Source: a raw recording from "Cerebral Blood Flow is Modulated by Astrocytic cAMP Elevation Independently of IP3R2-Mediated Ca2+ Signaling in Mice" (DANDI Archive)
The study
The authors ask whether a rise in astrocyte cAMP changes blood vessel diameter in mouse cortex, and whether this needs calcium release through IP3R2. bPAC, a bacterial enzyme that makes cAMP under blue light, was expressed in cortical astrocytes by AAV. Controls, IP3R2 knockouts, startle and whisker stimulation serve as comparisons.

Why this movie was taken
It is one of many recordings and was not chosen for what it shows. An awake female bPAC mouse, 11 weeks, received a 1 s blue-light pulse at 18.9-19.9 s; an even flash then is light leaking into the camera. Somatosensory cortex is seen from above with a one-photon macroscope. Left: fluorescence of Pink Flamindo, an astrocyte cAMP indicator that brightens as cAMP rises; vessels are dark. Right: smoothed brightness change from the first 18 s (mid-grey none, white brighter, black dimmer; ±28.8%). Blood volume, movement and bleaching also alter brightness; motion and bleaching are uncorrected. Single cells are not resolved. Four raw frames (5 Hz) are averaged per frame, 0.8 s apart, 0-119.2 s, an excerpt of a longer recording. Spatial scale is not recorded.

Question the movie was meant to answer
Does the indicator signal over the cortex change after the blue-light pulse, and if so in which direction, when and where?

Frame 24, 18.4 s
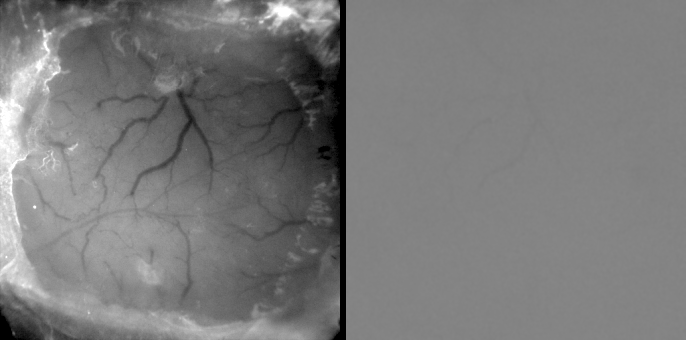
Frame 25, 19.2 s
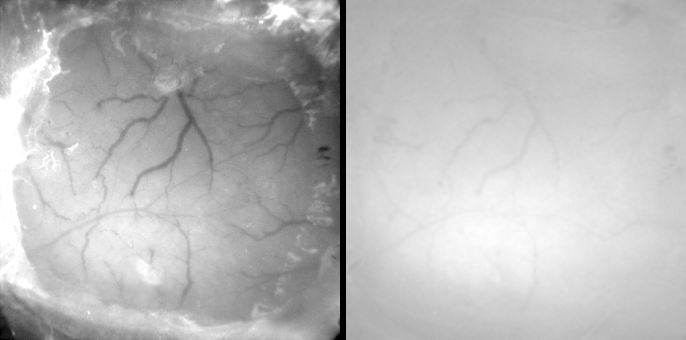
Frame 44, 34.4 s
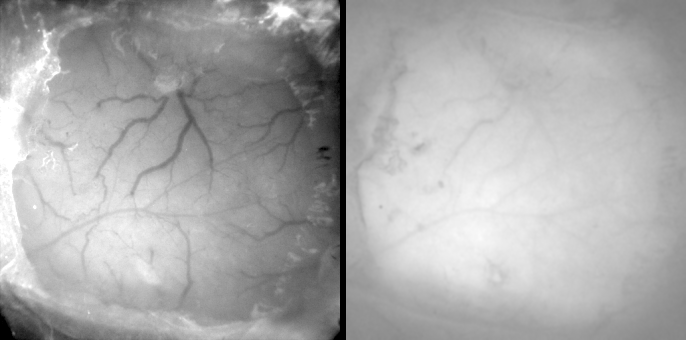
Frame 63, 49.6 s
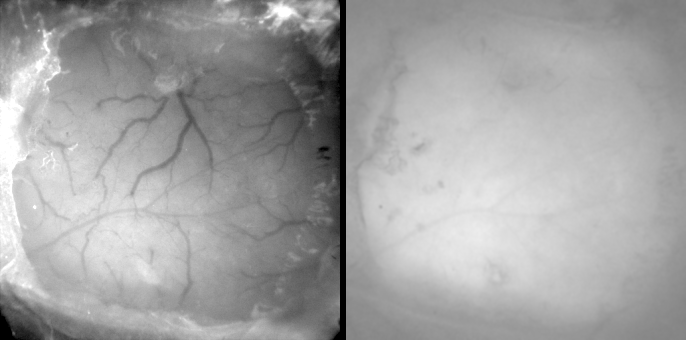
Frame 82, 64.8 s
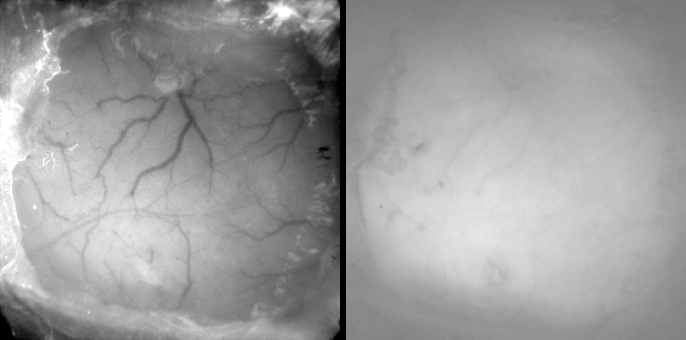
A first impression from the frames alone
The pale vessel and a side branch stay dark as a unit while the veins flicker independently. Seen: the pale vessel's trace persists to about 57.6 s although the tissue fades. From about 33.6 s a fine branch joining it is also visible in several frames. Venous branches come and go over the same period. Known: indicator-free blood in brighter tissue gives a dark trace, but that should shrink as the tissue fades. Inference: a sustained diameter or blood-volume increase in one arterial tree, outlasting the pulse by over 30 s, would fit. Defocus or the changing tissue halo remain alternatives, and no calibre change is resolved.

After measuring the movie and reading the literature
Pale artery nearly tracks tissue; veins fade sooner
After a light pulse raises cAMP in astrocytes, the dark trace of a pale, probably arterial vessel fades nearly as the surrounding tissue glow does, only slightly more slowly, while several veins lose their traces faster and fluctuate together; a small widening of the artery is possible but was not shown.

What cannot be tested comes first. No vessel diameter is resolved, no oxygenation channel exists, the single control is one mouse, and no knockout was offered. So dilation, and the cause of venous fading, are inferred.

The pale vessel and its branch are real. They do not stay equally dark. From 20 to 60 s the trunk's trace falls from 1.01 to 0.83 points as tissue falls from 27.2 to 21.2%, close to what an unchanged vessel would give. Trunk and right continuation reach 92% and 108% of their later depth change within the first 1.6 s after the flash, the branch 74%. No widening is seen. After 60 s the trace fades further.

Proportionality is not exact. Late/early ratios have medians above 1 in 3 of 3 arterial segments, clearly for the branch (1.27-1.52) and marginally to clearly for the trunk (1.26-1.31); the right continuation is compatible with 1. Against 40 random lines the trunk's excess is a few null SDs. The same mouse's second awake movie shows it in 0 of 3 segments. In mouse 238, 2 of 3 segments rise; in 242 none does by 60 s, though most do by 60-80 s.

Veins differ. In this movie 3 of 7 lose trace faster than tissue in every variant of the test (late/early 0.42-0.58), and others follow tissue; the same happens in 6 of 7 in 253 and 4 of 4 in 242, but not by 60 s in the pooled veins of 238. Under anaesthesia the trunk follows the tissue.

The first reader was right that the artery varies as a unit (3 of 3 pairs above r = 0.3) and separately from veins from 27 to 60 s (1 of 21 pairs). But the veins vary together (14 of 21 pairs), already before the pulse, when artery and vein were weakly related.

The simplest account is fixed optics plus haemodynamic change in veins, with a possible small arterial part. Defocus is not excluded: sharpness rose 19% after the pulse, in step with brightness. Averaging, smoothing and saturation do not explain the result, since the linearised left panel agrees.

The source paper was not readable; its title reports flow control by astrocyte cAMP. The nearest paper opened, PMC12554215, reports increased cortical flow with another cyclase, and fluorescence contamination by vessels is known (PMC12119086). What is left is the artery/vein difference, of modest interest. A plasma dye with line scans, plus isosbestic reflectance, would decide.

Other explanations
(1) Sustained arterial dilation or blood-volume increase. For: the excesses above, arterial covariation 3 of 3 pairs, 242 at 60-80 s, 238 A1 late/early 1.66-2.49. Against: no widening, 0 of 3 segments in the same mouse's other awake movie, trunk 60-80 s/early only 0.75-0.81. About 50% that it contributes here, about 65% in 238 or 242. Missing and decisive: direct diameter with plasma dye; cannot be run here. (2) Venous oxygenation or flow change: about 60% for the venous part; no reflectance channel, so mechanism untested. Against: fluctuations precede the pulse; some venous paling in the control; 238 vein V1 darkens rather than fades early (0.64 to 0.93). (3) Endfeet or peri-arterial tissue with slower cAMP decay, or non-uniform tissue halo: about 20%, not testable without cellular resolution. (4) Defocus: not excluded, about 15%. Image sharpness rose 19% at 20-27 s and 13% at 27-60 s, but contrast rises with brightness too, so this is not a clean focus test; large-vein width was stable. (5) Direct blue-light effect: 1 of 1 control negative, below 10%. (6) Motion, saturation, smoothing or averaging: below 5%.

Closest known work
Nearest paper opened: PMC12554215 (passages). A photoactivated cyclase (DdPAC) in cortical astrocytes raised cortical blood flow in anaesthetised mice. Same: astrocyte cAMP raised by light, flow response. Different: red light, flow imaging, no artery/vein separation in the passages read. Left as new: only the artery/vein difference in cAMP-indicator traces, uncalibrated and found in few mice. PMC12119086 (opened, passages): vessel dilation and oxygenation alter apparent fluorescence in mouse cortex; same artefact class, different indicator. PMC10487464 (opened, passages): astrocyte Gq calcium did not dilate arterioles; similar macroscope, different pathway. Abstract only: PMC5544736 (Pink Flamindo reports PAC-made cAMP) and PMC5290324 (light alone dilates vessels in naive mice). Vittani et al. 2024: not opened, no PMC id found.

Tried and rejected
My first draft said four of five veins fall; it left out V3b and V6, and with all seven and four variants the count is 3 of 7. It also left out the a check arterial ratios, which oppose strict proportionality. Arterial paths in 242 and 238 had been traced on the 27-60 s change map, a selection risk; retraced on the early map and on baseline, 238 A1 and A2 still rise, but 242 still shows no excess by 60 s and its A3 loses its 60-80 s excess on the baseline path. The first null lines failed and were replaced. Translation and dense flow misplaced paths in 248; those values, including the pooled ones in a check, are not used. Averaging (0.8 s) cannot create tens-of-seconds trends; smoothing and about 1% saturation in the right panel were checked with the linearised left panel, which agrees. The excesses equal about one grey level and rest on averaging along paths. Bleaching is uncorrected; the excerpt starts at raw frame 231, so earlier state is unknown. Bootstrap intervals use time blocks within one movie and do not cover mice. Artery and vein identity is by appearance, not dye or flow. The a check output was cut before the veins of 238.

